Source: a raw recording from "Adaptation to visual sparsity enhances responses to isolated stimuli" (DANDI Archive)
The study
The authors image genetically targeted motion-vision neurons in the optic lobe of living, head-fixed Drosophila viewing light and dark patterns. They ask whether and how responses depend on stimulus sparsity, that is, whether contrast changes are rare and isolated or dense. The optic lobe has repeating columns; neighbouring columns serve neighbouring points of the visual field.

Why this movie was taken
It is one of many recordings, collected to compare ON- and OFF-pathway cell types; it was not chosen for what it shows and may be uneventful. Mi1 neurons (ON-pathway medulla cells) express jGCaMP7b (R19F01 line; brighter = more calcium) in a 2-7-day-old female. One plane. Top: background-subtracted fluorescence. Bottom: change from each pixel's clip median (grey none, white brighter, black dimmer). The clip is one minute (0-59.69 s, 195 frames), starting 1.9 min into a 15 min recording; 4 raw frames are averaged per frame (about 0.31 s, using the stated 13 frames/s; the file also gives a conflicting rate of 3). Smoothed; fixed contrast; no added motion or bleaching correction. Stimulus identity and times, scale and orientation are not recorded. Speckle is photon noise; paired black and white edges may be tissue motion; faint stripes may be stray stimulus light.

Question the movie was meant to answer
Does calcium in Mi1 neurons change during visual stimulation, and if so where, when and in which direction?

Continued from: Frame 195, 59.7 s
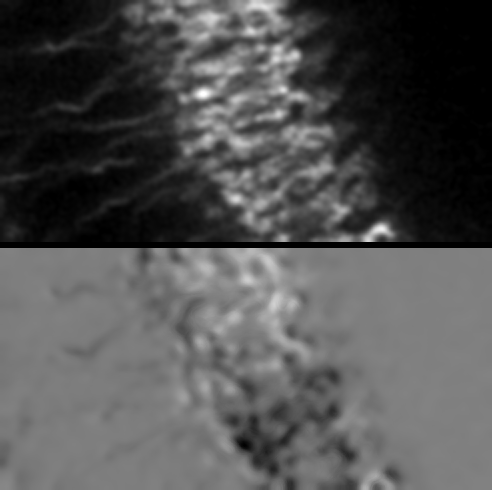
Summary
Mi1 neurons relay ON signals through the medulla, about one cell per column. Work elsewhere shows that light relieves them of L1's glutamatergic inhibition, that GABA receptors also shape the response (PMC6845231), with feedback from C2 cells restraining it (PMC13211874), and that Mi1 then excites T4. Here jGCaMP7b reports calcium in their arbors within one medulla layer.

One group of columns stayed about 30-36% above its clip median for some 14 s, then fell at 15.1-16.3 s, just as columns further along rose. It was below median by 27.4 s while columns further along stayed near or above theirs. At 35.7 s two low groups flanked a more active one. The first group, low for much of 36-46 s, recovered and was raised in short rises at 49.5-51.1 s while columns beyond it sank. One apparent column was briefly active at 47.7-48.0, 56.6-57.2 and 58.8 s. A broad rise led by the far end peaked around 54.2-54.8 s and faded unevenly. Local gain and loss of ON drive, or of inhibition, would explain these courses.

Two changes were shared by the whole array. Brightness fell slowly, from about 16% above median in the first 15 s to 9% below in the last 15 s, with the neurites following. Brief dips, for example at 28.9, 33.2, 37.5 and 42.8 s, also included the neurites. Bleaching, focus or common light changes could cause these.

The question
This movie answers it partly. Mi1 calcium very probably changes, in both directions and in separate column groups. The clearest evidence is the opposite step at 15.1 s, the reversal of the first group relative to its neighbours between 0.0 and 27.4 s, the low groups flanking active columns at 35.7 s, and the single column active at 47.7 s while its neighbours and the neurites were dim, then again at 56.6 and 58.8 s. Uniform bleaching or a global focus change would not readily produce these differences. Many individual steps are less certain, because the neurites brighten or dim with them, especially at 28-31, 42.5-43.4 and after 48.6 s, when the tissue is most displaced.

Whether visual stimulation causes the changes is not answered: stimulus identity and times are missing. The movie therefore cannot show ON selectivity or any effect of sparsity.

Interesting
1. Neighbouring column groups sometimes move in opposite directions (15.1 and 41.2-42.2 s). This could mean surround inhibition or simply different local light. I am fairly confident of the opposition, not its cause. Light a single column and measure its neighbours, with and without blocking candidate inhibitory inputs such as C2.

2. Calcium stayed raised for about 14 s in one group, whereas the single column's bursts lasted under about a second. Mi1 holds a plateau under maintained light in other work (PMC13211874), so sustained luminance signalled through L1, repeated stimulation or a drifting baseline could explain this. Confidence in sustained drive is moderate to low. Compare long light steps with brief flashes, silence L1, and image in darkness with a motion-reference fluorophore.

3. Array-wide dips include the neurites, which are probably Mi1 axons themselves. They could be calcium falling in many cells after a common darkening, or axial movement. Confidence in either is low, because nothing here is a calcium-independent reference. Co-express a red structural marker in Mi1 and present timed full-field dark steps.

